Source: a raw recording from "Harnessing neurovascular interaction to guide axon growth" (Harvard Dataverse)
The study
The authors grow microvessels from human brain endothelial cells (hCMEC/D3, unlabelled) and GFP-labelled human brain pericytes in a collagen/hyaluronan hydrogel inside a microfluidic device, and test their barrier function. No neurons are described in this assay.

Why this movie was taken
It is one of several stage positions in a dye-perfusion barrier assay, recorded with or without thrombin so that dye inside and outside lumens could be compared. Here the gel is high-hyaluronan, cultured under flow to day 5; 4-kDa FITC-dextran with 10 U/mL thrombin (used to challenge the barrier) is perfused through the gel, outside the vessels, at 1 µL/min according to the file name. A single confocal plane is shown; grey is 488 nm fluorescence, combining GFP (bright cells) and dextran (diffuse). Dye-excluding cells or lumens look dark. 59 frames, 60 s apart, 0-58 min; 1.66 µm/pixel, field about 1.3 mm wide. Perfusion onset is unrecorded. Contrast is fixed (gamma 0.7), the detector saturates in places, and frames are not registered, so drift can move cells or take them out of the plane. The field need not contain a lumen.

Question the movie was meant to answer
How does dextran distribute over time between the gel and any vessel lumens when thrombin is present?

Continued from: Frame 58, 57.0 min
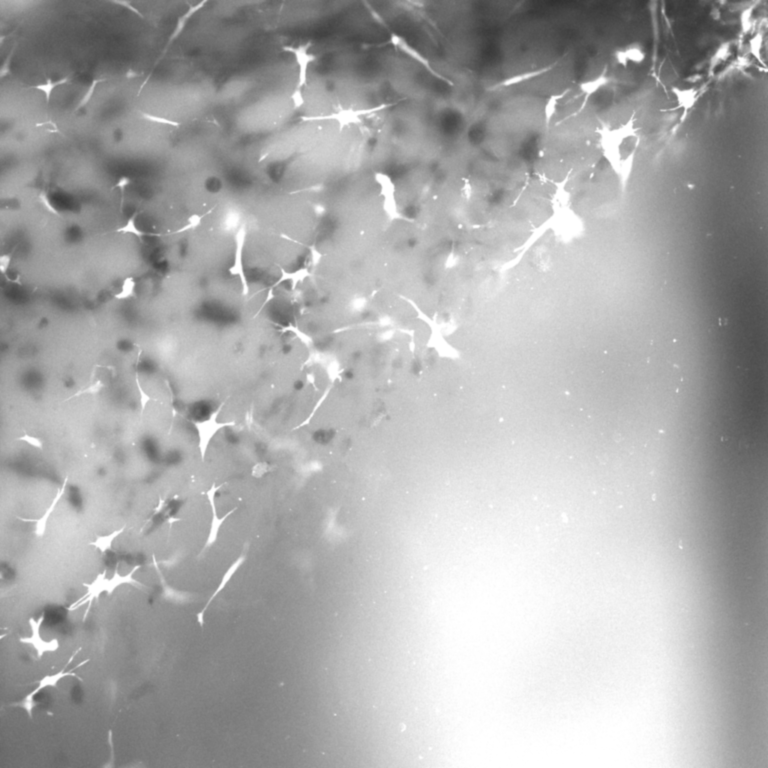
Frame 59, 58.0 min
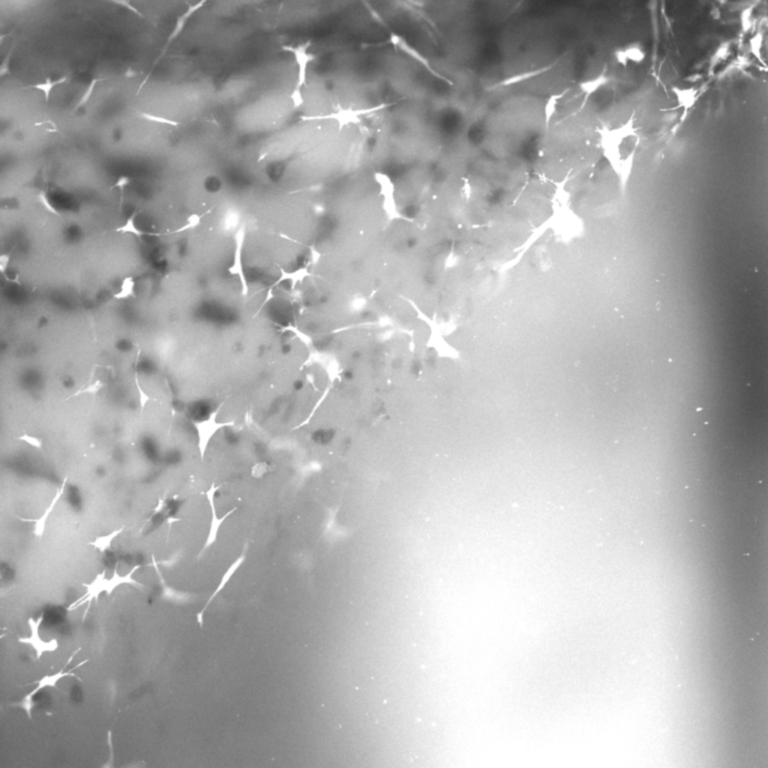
The system barely changes in this last minute. A concentrated dextran stream persists in the lower channel, and the specks take up new positions while the cells stay put, so the channel fluid is probably still moving. Gel and channel haze both fall by only about 1-2%, so supply and loss of dextran are close to balance and this minute says nothing about which exchanges faster.

The pericytes hold their branches and contacts. One thin process deep in the gel fades slightly without a clear shift, more likely focus than retraction.

GFP-negative patches still exclude dextran about 51 min after its arrival. Several line up deep in the gel as a curved, beaded row some 300 µm long, with a compact pericyte against it. This is perhaps an endothelial cord, but neither continuity nor a hollow centre can be seen. The movie therefore shows uneven, pulsed delivery of dextran, its retention in the gel after the first pulse, and a slow inward drift and recoil of the whole cell-bearing gel, with no widespread pericyte collapse. Without a confirmed lumen or a matched thrombin-free comparison, it cannot show whether thrombin opened the barrier.

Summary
Human brain pericytes form a branched, partly chained network in a collagen/hyaluronan gel. Unlabelled brain endothelial cells probably account for many of the dye-excluding patches among them. Beside the gel lies a presumed fluid channel. At 0 min the signal is essentially all pericyte GFP. A faint dextran haze appears there at 2 min, and the main front, presumably with thrombin, reaches the gel at 7 min. The rapid deep haze suggests flow or entry from above or below as well as diffusion. The channel then dims and from about 14-15 min holds less tracer than the gel, probably because fluid exchanges quickly while hydrogel releases dye slowly. A second wave builds from about 19 min, faster after 23 min, jumps at 32 min, pauses near 40 min and strengthens again by 48 min. A third pulse at 49 min peaks for only a minute or two but leaves a concentrated channel stream, and more tracer in the gel, through 58 min. After the front arrives, the cell-bearing gel draws together: deep cells move some 30-40 µm toward the channel by about 24-27 min, an apparent 4-5% in-plane convergence, then slowly move back. Pericytes show no widespread collapse, although the focal plane sweeps through the gel and partly returns, so subtle contraction of single cells could be hidden.

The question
The movie answers this partly for the gel and not at all for lumens. Dextran enters the gel abruptly (7-8 min), roughly doubles deep among the cells by 13 min, outlasts the first channel pulse (15-27 min) and rises further with the later ones (27-58 min). Supply is uneven, and the zone behind the upper pericyte chains stays dimmer than the main matrix. GFP-negative patches still exclude dextran at 58 min, about 51 min after the main front arrived. This is consistent with intact cells, but no patch can be traced as a hollow tube, so exclusion cannot be read as a sealed barrier. Without a confirmed lumen or a matched thrombin-free comparison, thrombin's effect on leak remains unknown. Focus drift, saturation and GFP sharing the dextran channel limit quantification further.

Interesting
1. Dark patches line up as a beaded row some 300 µm long (49-58 min), and others abut pericytes (48-58 min). They could be endothelial cords recruiting pericytes, or chance clusters. Confidence is low to moderate. Endothelial and junction staining (CD31, ZO-1), with z-stacks and a far-red lumen tracer, would test this.

2. The gel converges from about 8 min, stops by 27 min and recoils until 58 min, and the third pulse does not restart it. Another position in this assay shows a similar convergence and partial recoil, while a static culture without thrombin deforms by about 1% or less and a static low-hyaluronan gel with thrombin shows no net convergence. These differ in flow and gel too, so they do not isolate thrombin. Thrombin can contract collagen gels holding uterine smooth muscle cells within 30 min (PMC2645409), so transient cell traction is plausible, as is flow pressure. Confidence is moderate to high for deformation and low for cause. Embedded beads, flow stops, cell-free gels, and thrombin with or without a ROCK inhibitor would separate these.

3. The zone behind the upper pericyte chains fills poorly throughout, with a fairly sharp boundary (8-58 min). It could be denser matrix, poorly supplied gel or a device structure. Confidence is high that it is dimmer, low about why. Reflection imaging of collagen, labelled hyaluronan, z-stacks and FRAP of dextran on both sides would help.

